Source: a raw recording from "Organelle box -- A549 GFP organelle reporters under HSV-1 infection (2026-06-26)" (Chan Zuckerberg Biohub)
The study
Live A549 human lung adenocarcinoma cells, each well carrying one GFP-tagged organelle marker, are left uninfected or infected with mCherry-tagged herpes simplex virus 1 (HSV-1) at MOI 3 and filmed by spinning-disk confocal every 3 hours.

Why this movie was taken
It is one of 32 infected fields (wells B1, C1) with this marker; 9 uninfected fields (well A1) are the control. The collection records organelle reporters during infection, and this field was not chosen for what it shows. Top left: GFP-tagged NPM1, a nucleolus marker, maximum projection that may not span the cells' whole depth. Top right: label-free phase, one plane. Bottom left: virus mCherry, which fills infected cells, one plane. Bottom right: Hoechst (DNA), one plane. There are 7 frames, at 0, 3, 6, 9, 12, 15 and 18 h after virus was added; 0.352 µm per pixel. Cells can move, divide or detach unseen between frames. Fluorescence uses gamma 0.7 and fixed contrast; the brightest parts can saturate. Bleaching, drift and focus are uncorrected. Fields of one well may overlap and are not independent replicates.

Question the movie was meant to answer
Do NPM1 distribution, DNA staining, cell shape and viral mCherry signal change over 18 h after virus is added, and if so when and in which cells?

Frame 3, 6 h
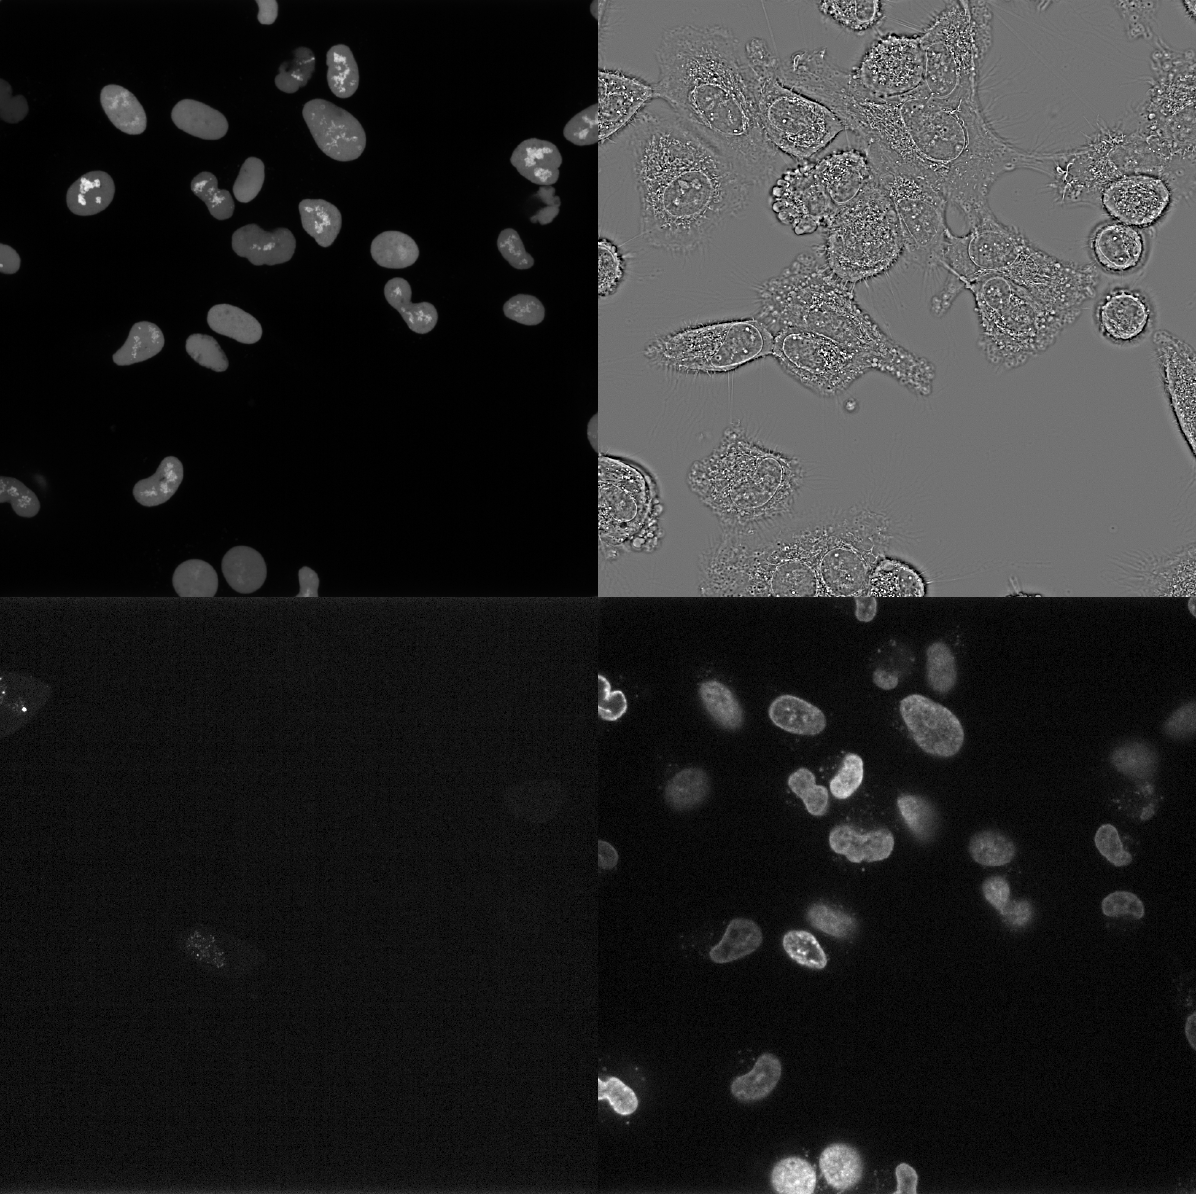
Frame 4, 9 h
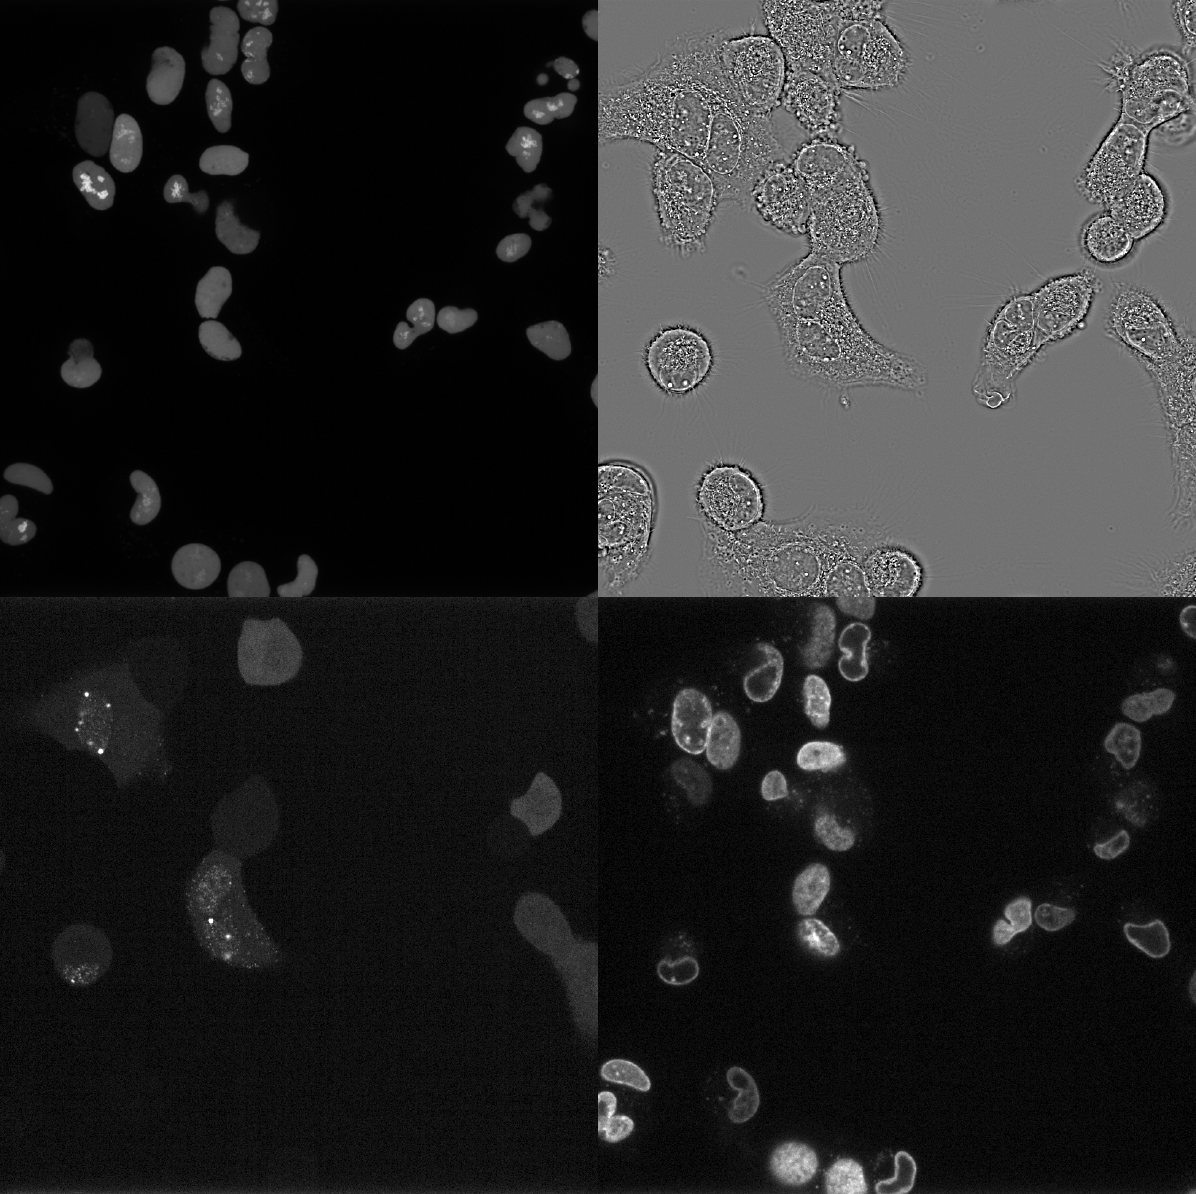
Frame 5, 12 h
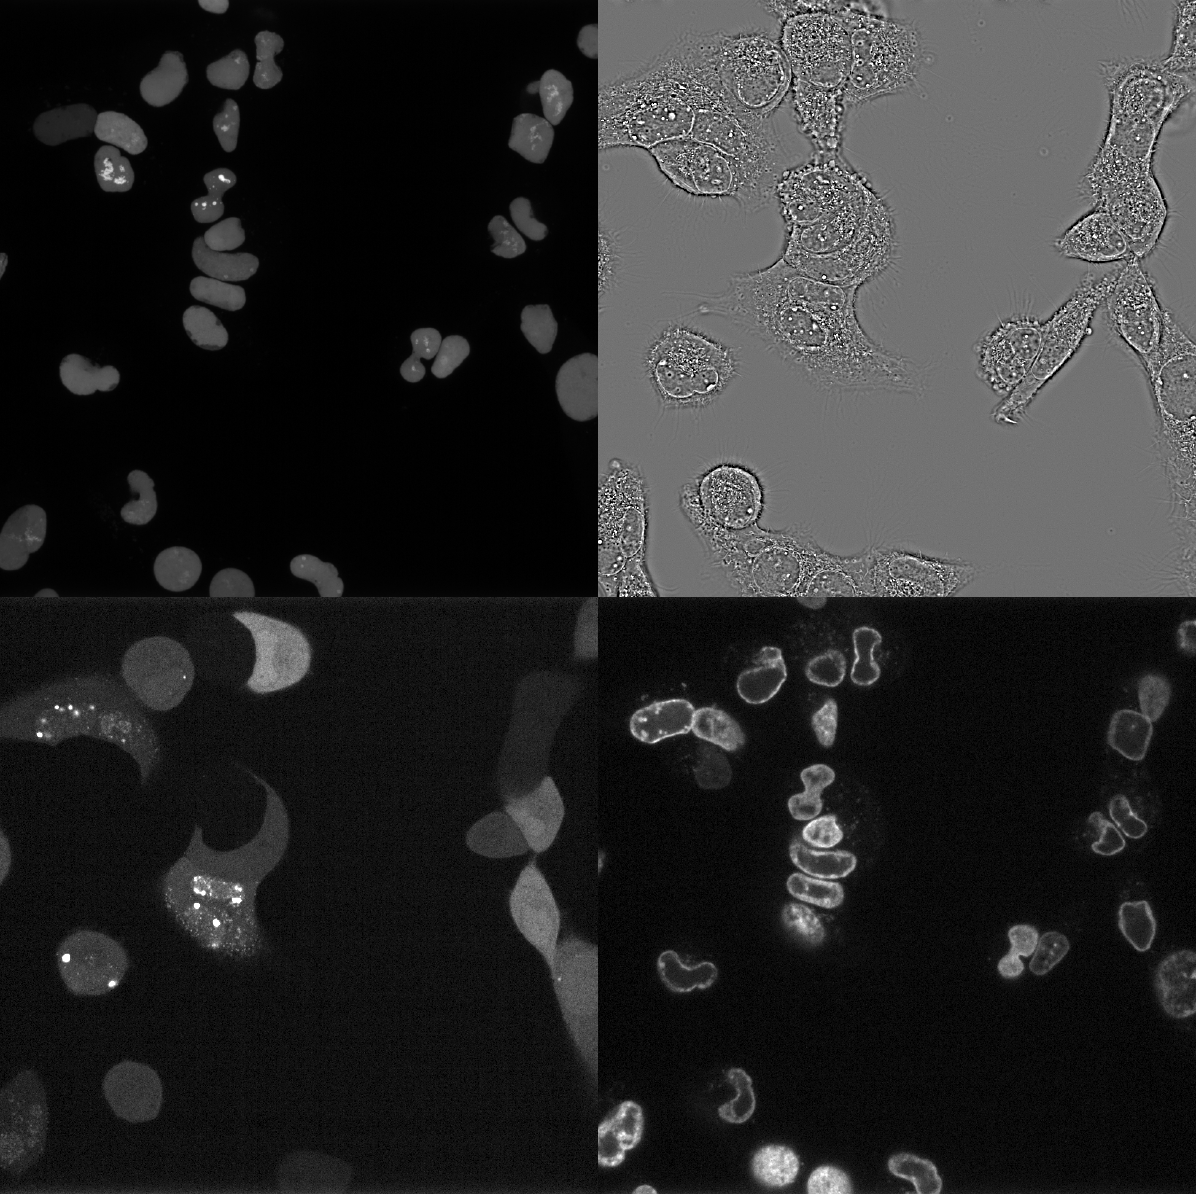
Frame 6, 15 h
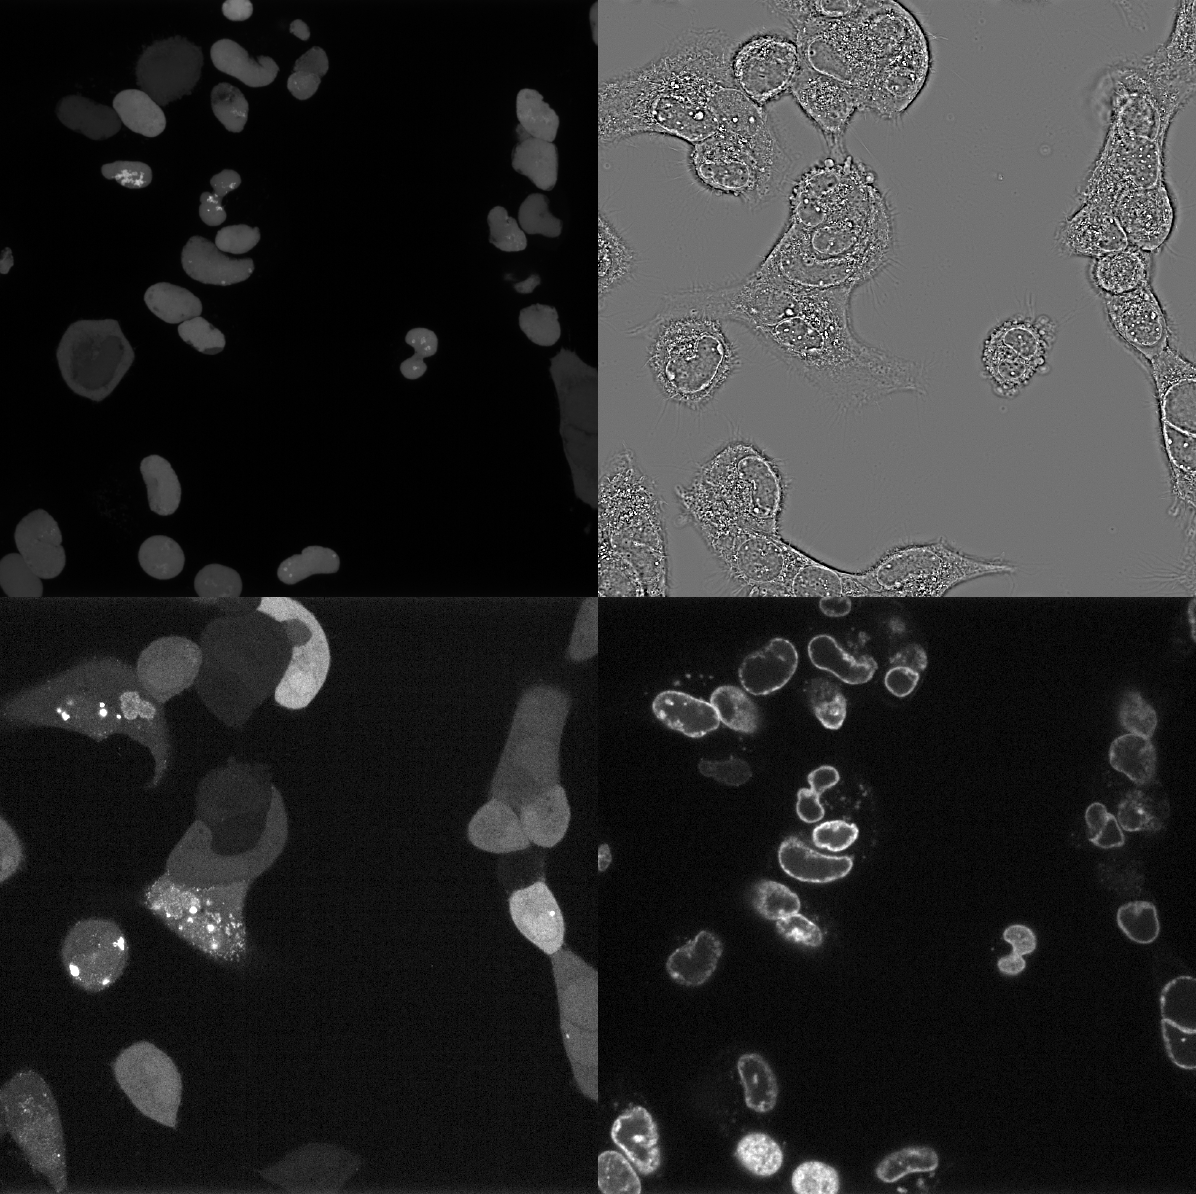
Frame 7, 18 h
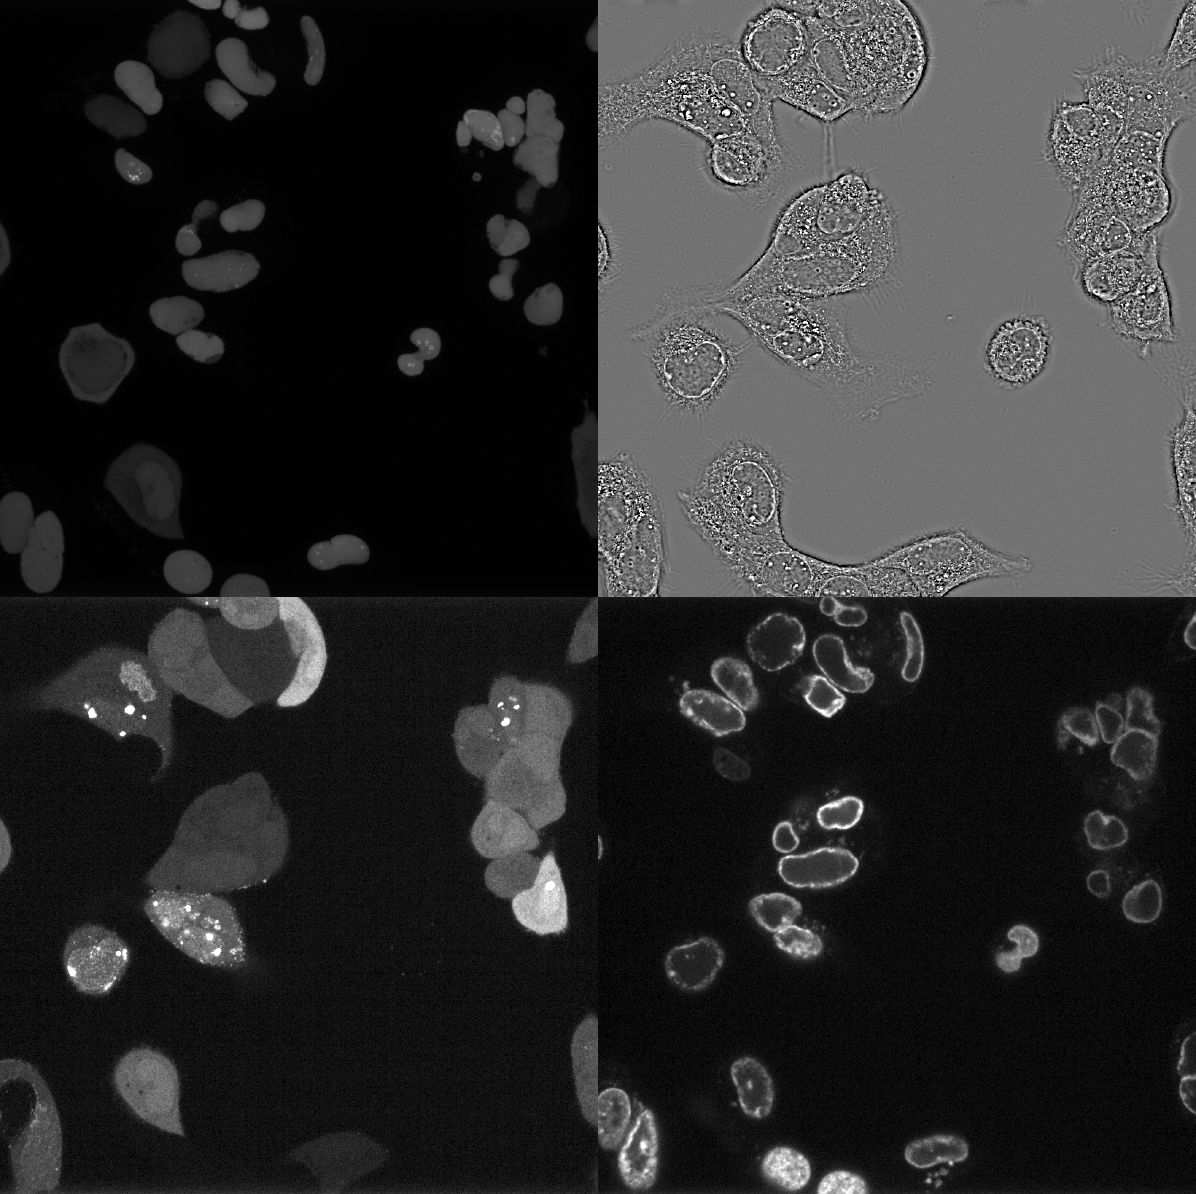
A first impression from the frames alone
NPM1 leaves the nucleus abruptly and ends up stronger in the cytoplasm than in the hollow nucleus. In the frames, NPM1 in the round left cell is almost wholly nuclear at 12 h, then fills the cell at 15 h with the nucleus darker than the cytoplasm, and stays so at 18 h. The chromatin rim remains and mCherry is still held in the cell. The teardrop cell is intermediate at 18 h, with NPM1 in the cytoplasm but still stronger in the nucleus. Established: NPM1 is normally retained in the nucleus, and HSV-1 can perturb pores and envelope. Inference: passive leakage would only equalise the two compartments, so the inversion suggests exclusion from replication compartments, cytoplasmic binding, or altered import and export. Projection adds cytoplasm above and below the nucleus, so the true inversion could be larger or smaller than it looks.

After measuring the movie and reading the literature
Herpes-infected nuclei suddenly spill their NPM1 protein
Late in herpes infection a minority of cells lose nuclear confinement of the protein NPM1, and in 7 of 11 such cells that could be measured it was at first brighter in the cytoplasm than over the nucleus; why it leaves, and why it is brighter outside, was not tested.

The tests that would establish a cause could not be run: no inert nuclear or cytoplasmic reporter, envelope marker, z-stack or inhibitor was available, and frames are 3 h apart. What follows separates what is seen from what is inferred.

SEEN. An infected nucleus usually keeps NPM1 even after its nucleoli dissolve. A minority stop doing so by 18 h, roughly 16 cells against 97 mCherry-positive nuclear masks. In the named cell, cytoplasm is 0.6 against nucleus 198 at 12 h, then 89 against 58 at 15 h and 84 against 68 at 18 h. In 5 of 5 tracked cells the cytoplasm goes from at most 1.3% of the nuclear level to bulk release within one frame, though other cells show only a faint haze. At first sight 7 of 11 measurable released cells, across all four infected fields, are brighter in the cytoplasm; 4 are not. The inversion is mostly not stable: the ratio falls in 7 of 8 cells followed. Two control fields show no released interphase cell in 14 field-frames. A control metaphase cell gives 1.32, and one control cell is unclassifiable.

COULD THE PROJECTION DO THIS? Release, no: the signal appears across the cell where there was none. The inversion, in part. A complete maximum projection can only add signal over the nucleus, which works against inversion. A truncated stack, dimming with depth, or cytoplasm best imaged at the base could create some of it. Rounding could explain some later fading, but not in B1_6, where the cell grew as its ratio fell.

INFERRED. Late failure of the nuclear barrier is the best account of release, about 65%. mCherry preceded release and was not lost in 5 of 5 cells, and the chromatin rim stays. Projected GFP was roughly kept in two cells but fell 12% and 26% in two others, so some loss is possible. Altered transport remains open.

The reader's inference from inversion to a specific process is only partly supported. Passive partition need not equal one, and mCherry is relatively more nuclear than NPM1 in all 7 inverted cells, but the imaging modes differ and 2 of the other 4 released cells go the opposite way. Binding to viral US11 is a candidate only.

KNOWN. The nearest paper opened, PMC6584977, shows dilated pores and envelope damage in fixed HSV-1-infected cells; UL24-driven dispersal of NPM1 is also known. What is left as new is the live timing of NPM1 release and its initial, mostly fading inversion. The primary 2011 B23 paper was not read. The archive's stacks, an inert reporter and 10-minute imaging would decide it.

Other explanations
For release:
1. Altered import or export with an intact envelope (about 25%). For: NPM1 shuttles. Against: near-complete loss within one frame. Needs an inert reporter and export inhibitor; not run.
2. Dying-cell membrane failure as the cause (about 8%). Against: mCherry not lost in 5 of 5. Later death is not excluded.
3. Mitosis (about 2%). Against: interphase-like phase outline and chromatin rim.

For inversion (not exclusive):
4. Size- or crowding-dependent exclusion of the NPM1-GFP oligomer from the viral nucleus (about 30%). For: in 7 of 7 inverted cells mCherry C/N is lower than GFP C/N (mCherry 0.63-1.05). Over all 11 it is lower in 9; against in 2 (teardrop 0.69 against 0.59; C1_4 1.16 against 0.96). mCherry is one plane and a different protein, so weak. Also against: HSV-1 is reported to fluidise the nucleus, and the inversion fades.
5. Cytoplasmic binding, for example viral US11 or ribosomes (about 25%). For: US11 binds NPM1 and associates with ribosomes. Against: smooth signal; C/N falls in 7 of 8 cells.
6. Optical or projection contribution (about 25%). See full report. Needs the archive's z-stacks; not available here.

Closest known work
Nearest opened: PMC6584977 (passages). Electron microscopy of HSV-1-infected Vero cells (9-24 h): dilated pores, nuclear material protruding, one possible membrane breakdown. Same: late impairment of the nuclear envelope. Differs: fixed cells; passages read report no host-protein release or ratio. Left as new: live timing of NPM1 release within 3 h and the initial inversion in 7 of 11 cells.

PMC3019417 (opened): UL24 redistributes NPM1/B23 in HSV-1 infection; no abrupt release or inversion described.
PMC10535440 (passages): UL24 disperses nucleolin through the nucleoplasm; different protein.
PMC13757682 (passages): review; NPM1 leaves nucleoli; cytoplasmic flooding not mentioned in passages read.
PMC4704560 (passages): NPM1 binds US11; biochemistry and transfection.
PMC12262588 (passages): HSV-1 fluidises the nucleus; no release in passages read.
PMC7575006 (abstract only): circovirus moves NPM1 to nucleoplasm and cytoplasm.
PMC2882321 (abstract only): viral ICP0 moves to the cytoplasm.
Not read: Lymberopoulos 2011 (Virology), the primary B23/UL24 paper, seen only as a citation; it could show late cytoplasmic B23.

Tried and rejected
- Ring scoring of every nucleus gave false positives in early frames and crowds; used only as a screen.
- The pre-release cytoplasm column of a check is invalid (mCherry mask filled the frame); replaced by a check. The C1_4 binucleate GFP sum in a check includes neighbours and is unused.
- My first draft treated two different C1_4 left-edge cells (1.19 at 15 h, 1.34 at 18 h) as one; corrected using a check, where they form one joined object and count once.
- 'All-or-none between neighbouring cells' is withdrawn: partial haze is visible.
- Two A1_5 objects at 12 h (frame 5) flagged by a check are a metaphase and a second mitotic-looking cell, not interphase release.
- Rounding as the full reason for the fading: the B1_6 cell's area grew (5151 to 6407 px) while C/N fell from 1.57 to 1.15, so rounding does not explain that cell.

